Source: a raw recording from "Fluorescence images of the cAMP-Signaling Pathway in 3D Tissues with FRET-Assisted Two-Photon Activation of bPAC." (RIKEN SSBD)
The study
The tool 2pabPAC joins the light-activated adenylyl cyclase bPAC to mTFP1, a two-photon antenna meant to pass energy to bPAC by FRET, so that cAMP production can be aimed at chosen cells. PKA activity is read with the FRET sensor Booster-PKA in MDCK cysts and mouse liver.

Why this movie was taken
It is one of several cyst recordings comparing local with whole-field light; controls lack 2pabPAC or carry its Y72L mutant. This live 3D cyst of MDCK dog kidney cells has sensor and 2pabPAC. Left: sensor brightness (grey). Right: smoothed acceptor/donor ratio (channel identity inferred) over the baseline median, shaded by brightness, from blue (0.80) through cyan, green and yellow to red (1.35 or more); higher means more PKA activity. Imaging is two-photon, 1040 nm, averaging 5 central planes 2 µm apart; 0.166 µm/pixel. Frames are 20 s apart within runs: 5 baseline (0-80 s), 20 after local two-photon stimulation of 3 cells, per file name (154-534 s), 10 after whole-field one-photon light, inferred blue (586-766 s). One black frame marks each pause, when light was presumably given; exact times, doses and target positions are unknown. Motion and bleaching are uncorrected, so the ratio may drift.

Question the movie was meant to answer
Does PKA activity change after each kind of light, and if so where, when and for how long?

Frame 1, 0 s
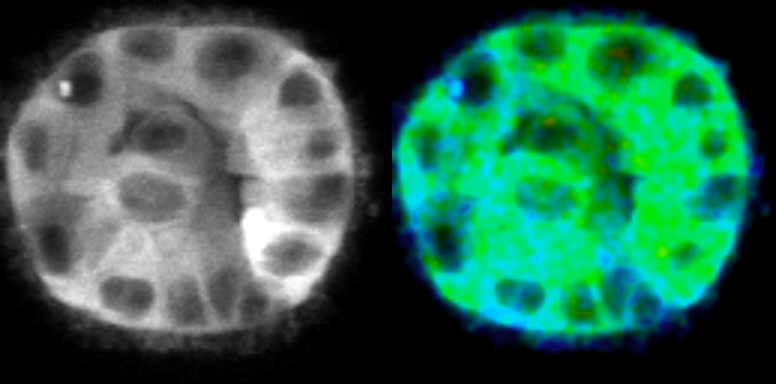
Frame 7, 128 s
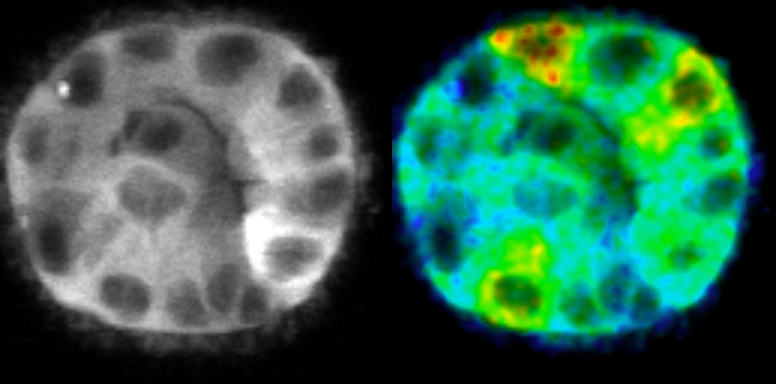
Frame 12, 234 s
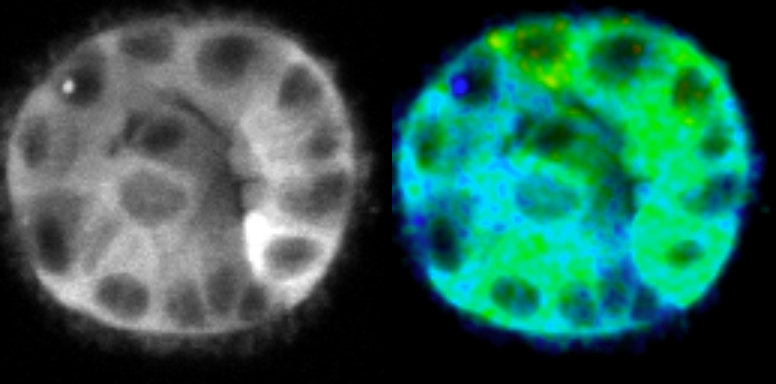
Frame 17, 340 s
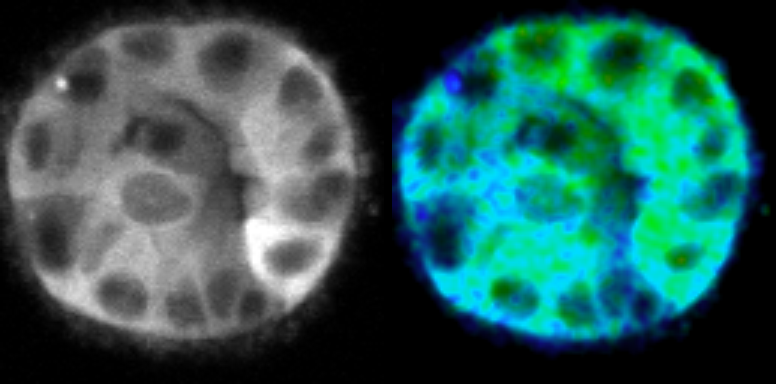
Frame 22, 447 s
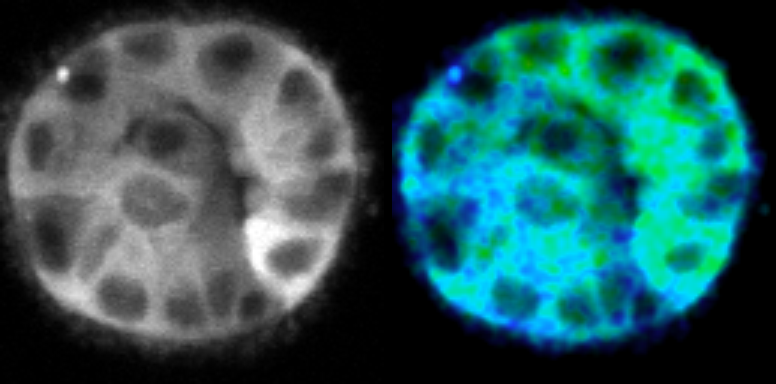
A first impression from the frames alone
PKA pulses stop at cell borders, even in a cell lying between two sources. Seen: three cells rise together in the first frame after local light, and the ratio drops sharply at their borders. The cell between two of the targets contacts or nearly contacts both, yet its cytoplasm does not rise then or later. It is the best internal test in this cyst for additive spread. Known: cAMP can pass gap junctions, and MDCK cells can activate PKA in neighbours through released PGE2. Inference: phosphodiesterases outpace leakage, coupling is weak, or cAMP spreads below the level needed for visible PKA activity. The later whole-field response shows that neighbouring cells could respond to their own cAMP.

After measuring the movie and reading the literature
Light-triggered kinase pulses mostly stay in targeted cells
When aimed light made three cells of a kidney-cell ball produce the messenger cAMP, the one cell lying between two of them showed no clear response, and neither did two such areas in a second ball, but two in a third ball responded weakly.

Aimed light made three cells in a ball of kidney epithelial cells produce cAMP, while a sensor reported PKA activity in them and their neighbours. Does the signal leak, especially into a cell between two sources?

The tests that would name a cause (coupling, phosphodiesterase and prostaglandin blockers, a cAMP sensor) cannot be run on these files. What can be counted is this: of five regions lying between two targets, in three cysts, three show no prompt rise and two do. The rule is therefore not general.

In the main cyst the targets rise by 0.12-0.15 and fade over minutes. The flanked cell stays between -0.005 and +0.002 of distant cells when averaged whole. Signals of 10% and 15% of the target response would have been found in 83% and 100% of trials, 5% in only 31%. The cell rises by 0.228 under whole-field light, so it could respond. One measurement goes against a strict null: its margin, 1.5-4 um from a target, reads +0.010 later on, reached by 0.8% of null patches. It was picked among about 24 comparisons, the next strip reads -0.008, and rings around the targets elsewhere show no common rise. A late 1% local rise stays open.

In cyst 20200715 the wedges between targets rise by 0.044 and 0.021, above all null patches. Its active patches are about twice as large and cover more than one nucleus. Leakage, stray light and overlap in depth all fit; only one of four strips is significantly delayed. A further cyst has one target and cannot test flanking.

Could processing have made this? The ratio was read from a smoothed colour display of a five-plane mean. That can soften edges, so their sharpness says nothing below about 1.5 um, and can dilute a rise confined to one plane. It cannot easily create the pulses: the same detector finds none in two of two controls without the light enzyme.

Cause is inference. Dye injected into resting MDCK monolayers stained about two cells, which fits weak coupling, but phosphodiesterases and a PKA threshold fit too. The nearest paper opened, PMC10945702, shows PGE2-driven spread in the same cells after calcium transients; here cAMP is the trigger and no such wide spread appears.

The source paper was not found. The record says the tool aims cAMP at chosen cells, so confinement is largely the design. New here are only the measured limit in one flanked cell and the exception in one sister cyst.

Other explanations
1. Phosphodiesterases outpace leakage. For: target responses fade within minutes, although loss of a kinase signal also depends on phosphatases and on the light enzyme switching off. Against: no inhibitor, no coupling test. Probability 0.25 as main cause.
2. cAMP spreads but stays below the PKA threshold. For: an abstract reports that PKA in cells needs more cAMP than in vitro (PMC5658382, a check, not opened); 20200715, with larger active areas and responses, shows weak neighbour rises. Against: no test of dose. Probability 0.2 as main cause.
3. Flanked cell lacks tool or sensor. Against: whole-field rise of 0.228. Under 0.02.
4. Bleaching, drift or averaging hides a rise. Drift is shared by far cells and subtracted; an added rise of 10% is recovered 83% of the time. A rise in one plane only, diluted by the five-plane mean, or within 1.5 um of the border could be missed. 0.1 for a missed rise of that kind.
5. For 20200715: stray or oversized stimulation, or overlap in depth, rather than transfer. For: active patches of 297-378 um2 cover more than one nucleus, and secondary cells mostly decay from frame 7; 3 of 4 wedge strips show no significant delay. Against: the strip 4-9 um from targets in the left-bottom wedge is later (frames 8-9 minus 7: +0.024, reached by 2.4% of null patches) while targets fall by 0.029. About 0.65 for stray light or overlap.

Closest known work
Nearest opened: PMC10945702 (passages). Same MDCK cells and Booster-PKA; a calcium transient in one cell releases PGE2 that activates PKA in neighbours, abolished by EP2, EP4 and COX inhibitors. Here cAMP is the trigger and prompt spread is not seen in 3 of 5 flanked regions.
PMC8230150 (passages): dye transfer in MDCK monolayers, about 1.9-2.0 stained cells per injection at rest; dye, not cAMP.
PMC12704752 (passages): cAMP passes through gap junctions in mouse follicles within about 10 minutes, reduced by carbenoxolone; a coupled tissue and a sustained stimulus.
Abstract or opening only: PMC11496778, PMC5769656 (wounding of MDCK cells and cAMP), PMC5658382, PMC3674318, PMC8522238 (bPAC used to study cAMP cell-autonomously).
Left as new: only the measured limit in a flanked cyst cell and the weak rises in 20200715; the literature found is limited to ten searches of open papers.

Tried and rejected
'No later rise at all': withdrawn after a check, because the near strip of the flanked cell reads +0.010 late. Rings around each target outside that cell do not share one trend (late +0.006, -0.013, +0.003 at 1.5-2.5 um; -0.001, -0.010, +0.004 at 2.5-4 um), so the late rise is not general.
'Confinement repeats in 2 of 3 sister cysts': narrowed, because one of them has a single target and inconclusive neighbours.
'Later peak further from the source' in 20200715: holds for 1 of 4 strips only.
Cyst shift as cause of the 20200715 rises: registration of shifts up to 1.7 px left them in place.
Controls: smoothed maxima reached 0.03-0.05 at single spots, so lone weak spots were not trusted, but no patch passed the detector.
Searches for cAMP transfer in MDCK cells found no direct test.

